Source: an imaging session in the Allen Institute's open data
# Two repertoires in one patch of motor cortex

For sixteen minutes, a mouse earned water with the bursts of one neuron in its motor cortex. Five seconds after its last reward, while trials were still running, a different set of cells in the same patch switched on. They had been mostly quiet during the task. They now stayed active, with short breaks, for about three minutes, and in that time the neuron that had earned the water did not burst once.

The experiment was built to watch a neuron being trained, but this neuron showed no measurable learning. It worked from the first trial, probably because it already belonged to a widespread pattern of activity that the start of a trial could set off. Quick success depended on that opening burst, which came mostly when the previous trial had been rewarded.

## The circuit and the experiment

Layer 2/3 of motor cortex combines sensory and thalamic input with local excitation and inhibition, and passes the result to the deeper cells that command movement. A brain-computer interface simplifies this system by making one chosen cell, the conditioned neuron, the only output that counts.

The mouse was a six-month-old male in its fifth logged session. Its excitatory neurons carried the calcium indicator jGCaMP8s, which brightens when a cell fires. One plane of primary motor cortex, 150 µm deep, was imaged 58 times a second, and 286 cell bodies in it were clearly active. Activity is given as percent change from baseline fluorescence. Distances assume a field about 830 µm wide, which fits the size of the cell bodies; the logged scale would double them.

A tone opened each trial. The conditioned neuron's fluorescence then drove a water spout towards the mouth, with a delay of at most 0.4 s. The spout had to travel 13 steps within ten seconds. The mouse won 87 of 109 trials. A few minutes of rest came before and after the task. At both ends of the session, a laser delivered 92 ms pulses to 50 sites, one at a time, to fire cells carrying the light-gated channel ChRmine.

No record of body movement or pupil size was available. All the measurements below come from this one session, and the mechanisms are interpretations.

## A second group of cells takes over

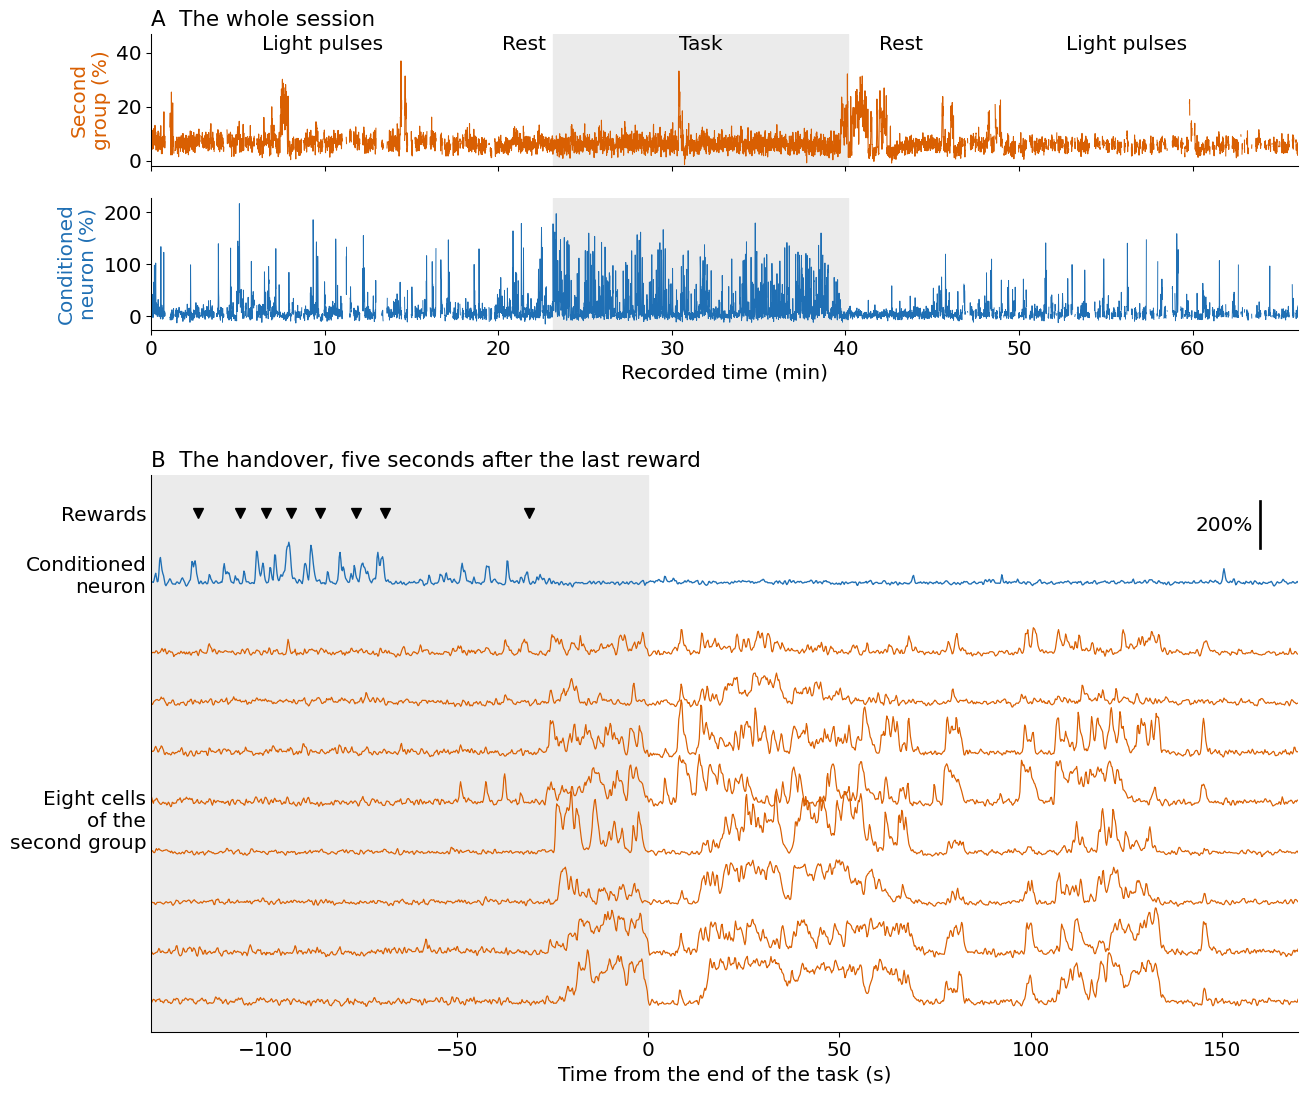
The second group comprised about 36 cells, 13% of the active population, recognised by their joint activity in the rest after the task. During ordinary trials the median member produced 0.7 calcium events a minute. During the group's episodes it produced 12.6, while the median non-member slowed from 2.7 to 1.2, partly because the task had ended. One member, nearly silent through the task, stayed bright for 42 s without a break, averaging about 140% above baseline. (The simultaneous drop at time zero in the lower panel marks an 18 s pause in recording.) Yet the neuropil, the mesh of axons and dendrites between cell bodies, was about as bright during the episodes as in the surrounding rest. The circuit had changed which cells were active with little change in its overall level.

The conditioned neuron managed one burst in 147 s of second-group activity, against about 13 a minute in the task. On the last two trials it moved the spout by one step and then by none. The group need not have silenced it, however. The neuron was already faltering, with two misses and a last-moment win just before the handover. In the rest that followed, it burst only about twice a minute even when the group was off.

The group's pattern was a recurring one. It appeared once in the middle of the task, for about ten seconds, and matched the later episodes cell by cell with a correlation of 0.64. Ordinary ten-second stretches stayed below 0.3. It also appeared during the first block of light pulses, before the day's training (correlation 0.85). Members were loosely clustered, on average 220 µm apart against 335 µm for random cells, and one lay only 16 µm from the conditioned neuron.

A shift of focus is an unlikely explanation. Members rose and fell on their own schedules within an episode, and 23 cells brightened by more than 15% while only three dimmed that much. Nine in ten bright but inactive structures changed by less than 10%.

The group does not explain failure in general, since 19 of the 22 misses happened without it. Nor did single members ignite it. Three were laser targets and responded strongly, but the other members changed by less than 0.5% on average.

My guess is that these cells accompany a different behaviour, such as grooming, which would fit long, interrupted bouts in motor cortex after a spell of drinking. Input carrying a different motor programme could select these cells, with local inhibition holding down the rest. Without video, the behaviour remains unidentified.

## The conditioned neuron was useful from the start

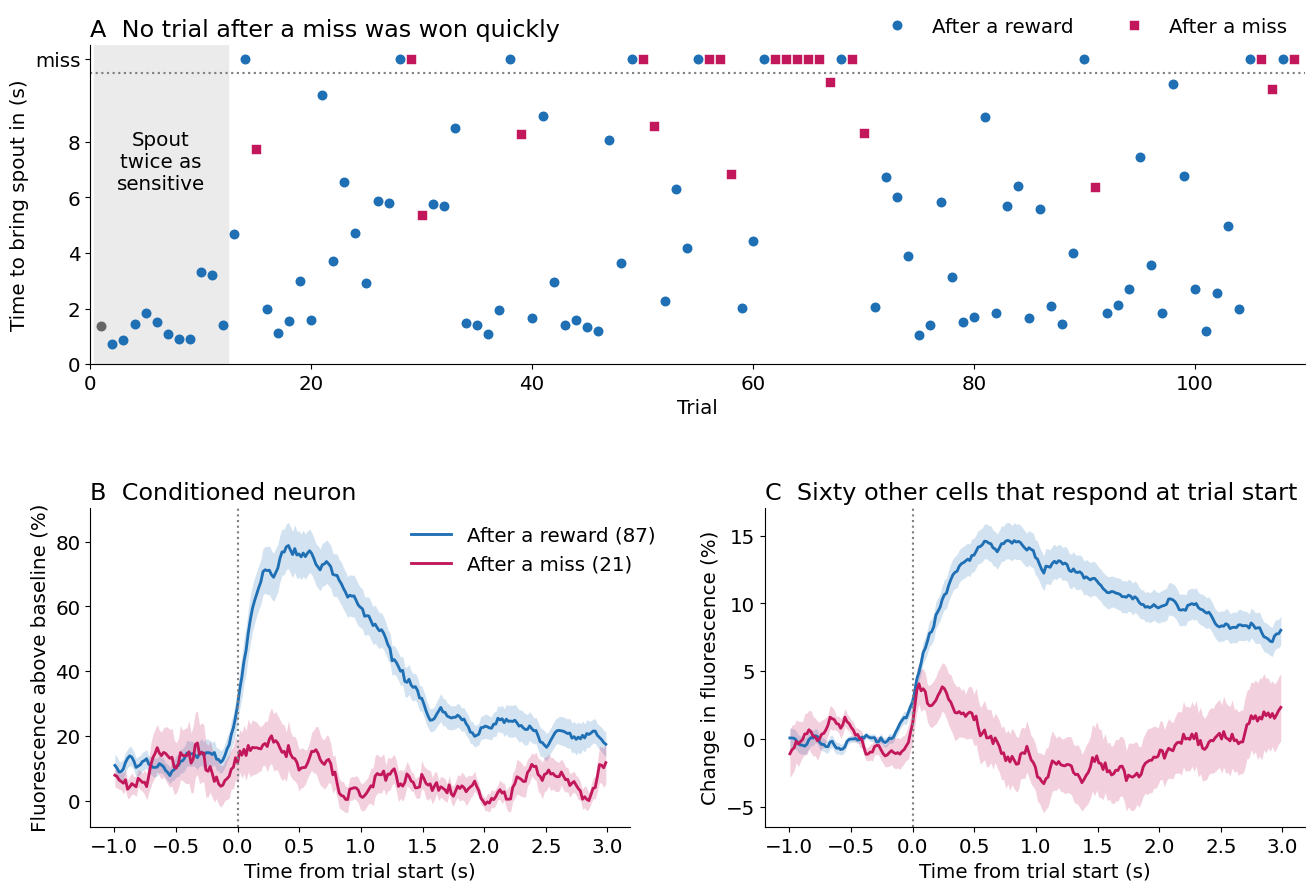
The neuron brought the spout in within 1.4 s on the very first trial, and it won the first twelve trials in a median of 1.4 s. Performance then fell, to 77% success over the remaining trials. Much of that drop probably came from the apparatus. During the first twelve trials the spout moved about 2.1 times as far for the same fluorescence as it did later, as if the task had been made harder by hand.

The neuron did not make up the difference. After trial twelve, time to success showed no trend (rank correlation 0.06). The cell's activity in the first second of trials that followed a reward averaged 67% in the first twelve trials and 75% in the last third of the task, with no reliable rise. Its activity just before reward did not rise either.

The task did change how often and when the cell fired. Bursts doubled from 6.5 a minute in the preceding rest to 13, while their size barely changed (peaks of 114% and 125%). By an estimate of how fluorescence drove the spout at the harder setting, that resting activity alone would have won 40 to 50% of trials. Task activity sampled at random moments would have won 67%, but only 9% within 2.5 s, against the actual 30%. Extra bursts therefore bought most of the added success, and their timing bought speed.

Other work with this task found that conditioned neurons increase their activity 2.2-fold on average within 40 trials (Daie and colleagues, 2026, a bioRxiv preprint). Those cells were chosen for weak responses to trial start. This neuron had one of the two most reliable trial-start responses of all 286 cells. It may have left the mouse little to learn, or inherited a strategy from earlier days.

## The opening burst comes mostly after a reward

The conditioned neuron burst within the first second on 62 of 87 trials that followed a reward, but on only 4 of 21 that followed a miss. Its mean activity in that second was 69% against 15%. After a reward, 57 of 87 trials were won within five seconds. After a miss, none of the 21 was, and overall success fell from 89% to 43%.

The difference ran through the circuit. The 60 other cells that responded most reliably at trial start brightened by 12% over the first second after a reward, but by only 1% after a miss. Their brief flicker after a miss may not be neural, since the whole image stepped up by 2 to 3% as a trial opened and dropped as abruptly when it ended.

Slow changes in alertness could produce much of this. Mice are known to drift between engaged and disengaged states that last minutes and track arousal (Hulsey and colleagues, 2024, Cell Reports), and misses here did come in runs. The lapse usually preceded the first miss: eight of the ten losing runs began with a trial that followed a reward yet had no opening burst. Still, outcome predicted the next trial even among trials with no opening burst. When such a trial was eventually won, the next opened with a burst in 14 of 20 cases. When it was lost, the next did so in 4 of 17. Either the reward restored the response, or the late win showed that the mouse had already re-engaged.

The trigger is uncertain. The burst began about 0.1 s before the trial opened, around the time the spout withdraws. The spout withdraws further after a reward, so it may simply be a stronger stimulus then. However, only one of five misses that ended with the spout most of the way in was followed by a burst. A reward also brought drinking, an enforced pause in the neuron's activity and a longer wait for the next trial (about 4.6 s against 1.3 s), and these influences cannot be separated here.

One plausible reading is that drinking leaves the mouse ready to answer the departing spout with a movement, which recruits the neuron and earns the next drink. Such a loop would sustain both winning and losing streaks. The worst stretch held eight misses in nine trials.

## The task reused a pattern already present at rest

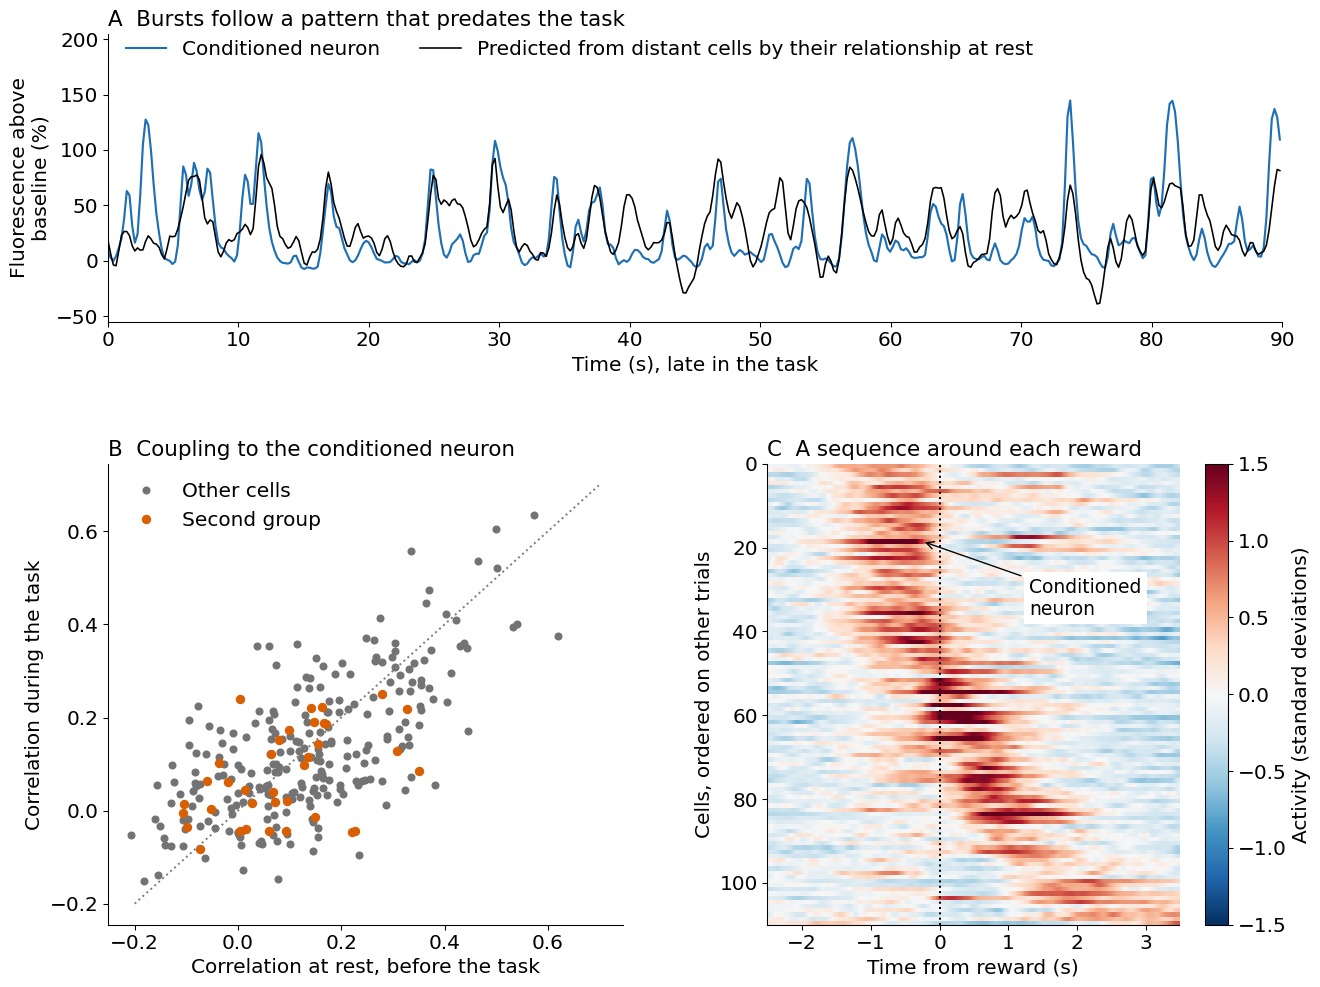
The conditioned neuron had many partners. In the rest before the task, 48 cells fluctuated with it at correlations above 0.3, where chance gave at most two. They lay a median of 220 µm from it and as far as 730 µm. The cells most closely coupled to it at rest tended to remain so in the task (correlation of 0.67 across cells).

These resting relationships were enough to anticipate much of its task activity. Cells more than 100 µm away, weighted only by how they had behaved in 3.4 minutes of rest, predicted its task trace with a correlation of 0.68. Time-shifted activity reached at most about 0.1, and weights taken from the task itself did only a little better than the resting ones, at 0.76. The prediction weakened just slightly, from 0.71 in the first quarter of the task to 0.66 in the last. The neuron never broke away from its partners.

Much of this was a general rise and fall of the whole field, since the neuropil alone correlated with the neuron at 0.54. With that shared signal removed, only seven partners remained above 0.3, all within 330 µm. Together, though, the distant cells still predicted the neuron at 0.49, so the identity of the active cells mattered too.

Such field-wide coordination suggests a common input, perhaps from thalamus or other cortical areas during a movement. The mouse may have controlled the spout by repeating something it already did spontaneously.

## Other cells take over during drinking

The pattern that moved the spout ended as the water arrived. The conditioned neuron peaked at about 90% half a second before the logged reward and averaged only 8% shortly afterwards, while the mouse licked about 6.5 times a second. Other cells took over in a repeatable order. Among the 110 most strongly recruited, 48 peaked before the logged reward, 49 in the next 1.5 s, roughly the length of the lick bout, and 13 later still. The log appears to run about 0.3 s behind the images, so every peak probably fell that much later relative to the water. A cell's peak time differed by a median of only 0.19 s between alternate trials. The sequence probably follows the mouse's actions: working for the spout, licking, then settling.

Most active cells registered the task somehow. About 226 of the 286 rose or fell at some phase of the trial, whether the neuropil's contribution was removed partly or fully. The number rising at trial start was less certain, roughly 50 to 120. The pause before a trial was mostly quiet, with only 9 to 26 cells above their task average.

With the usual neuropil correction, 30 to 40 cells followed no phase of the task, and only a fifth of them belonged to the second group. Ignoring the task was thus not the mark of that group, half of whose members also showed some task-timed increase.

## Local stimulation mainly suppresses

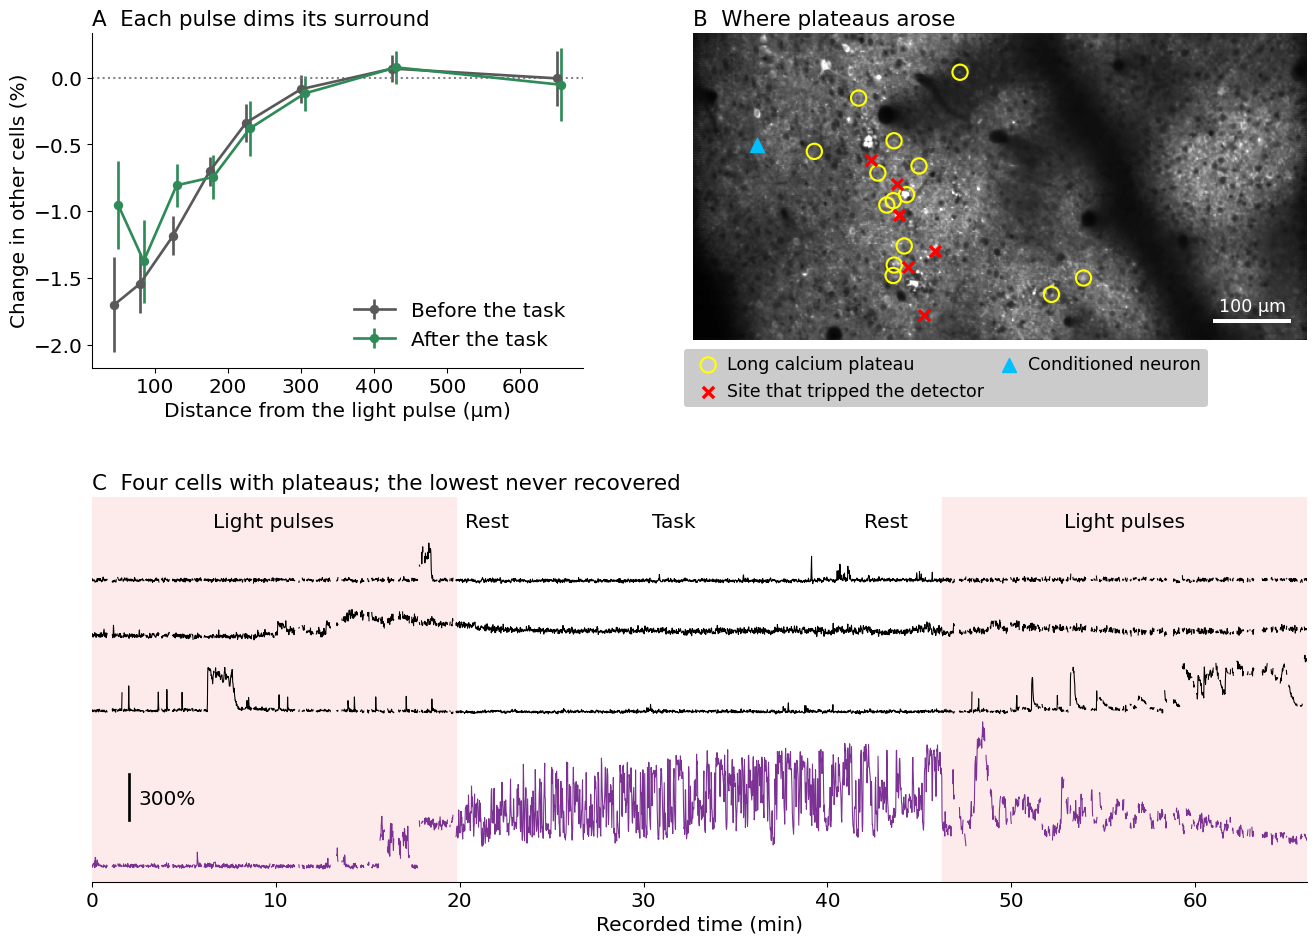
Light reliably fired the targeted cell at 37 of the 45 sites with enough usable pulses, raising its fluorescence by a median of 104% before the task and 86% afterwards. Out to 60 µm the neuropil brightened too, which makes the apparent dimming of the nearest cells unreliable. Cells 60 to 150 µm away dimmed by about 1.2%, and this ring fell below distant cells at 35 of the 37 sites. The effect faded to nothing by about 300 µm. It was roughly twice as large in the more active half of the cells, which have more firing to lose. The neuropil in the ring also dipped, most deeply 0.2 s after the pulse began, and recovered by half a second.

A similar suppressive surround is known from auditory and parietal cortex (Khoury, Ferrone and Runyan, 2025, Journal of Neuroscience). The likely route runs from the stimulated excitatory cell through nearby inhibitory neurons, which were not labelled here.

One result argues against crediting it to a single cell. At the eight sites where the visible target responded weakly or not at all, the surround was about as deep. The light may have fired cells above or below the imaged plane, or affected the tissue by another route.

Strong effects of one cell on another were too rare to establish. Four of 10,458 pairs showed strong excitation, where chance gave about two. The task left no detectable change: 53 pairs appeared altered, against 55 expected by chance, and the surround was similar before and after (1.3% and 1.0%). No site measurably excited the conditioned neuron. With only about 15 usable pulses per site in each block, modest synaptic changes would have been missed.

## Some cells near the laser got stuck on

The most unusual cells were probably made so by the experiment. During the stimulation blocks, 14 of 554 cell-shaped outlines, counting quiet ones, entered calcium plateaus at least 80% above baseline and lasting 25 s or more (8 to 19 cells under other definitions). Only two did so in a similar amount of rest and task time.

The plateaus clustered around six sites where pulses repeatedly shut down the light detector, presumably by producing an intense flash. Nine of the 14 cells lay within 50 µm of those sites, a zone holding only 8% of the outlines. Shutdowns grew from 39 in the first block to 89 in the second, blanking 18% and 26% of the recording time.

One cell, 20 µm from such a site, was almost silent for the first 13 minutes. By minute 18 it had locked into a bright state, and it never returned to baseline in the remaining 48 minutes of recording. During the task it was about four times as bright as it had been. It still rose and fell with the surrounding network, about half a second behind, so it seems to have kept receiving input.

Local light injury, leaving cells leaky or depolarised, is the most likely explanation, though it was not verified. The conditioned neuron lay 155 µm from the nearest of these sites. Two members of the second group did have such plateaus. That group's own episodes looked different, recurring long after the laser was off and involving cells spread over half a millimetre, but a contribution from injury cannot be excluded.

## What this session suggests

This patch of cortex held at least two recurring patterns, both present before the day's training. The interface read from one of them, and the mouse succeeded when that pattern came more often and at the right moment, most readily just after a reward. Firing a few members of either pattern, one at a time, did not start it, and input from elsewhere may choose between them. A neuron can therefore control a device well without any sign of being retrained, but its usefulness rises and falls with the state of the circuit around it.

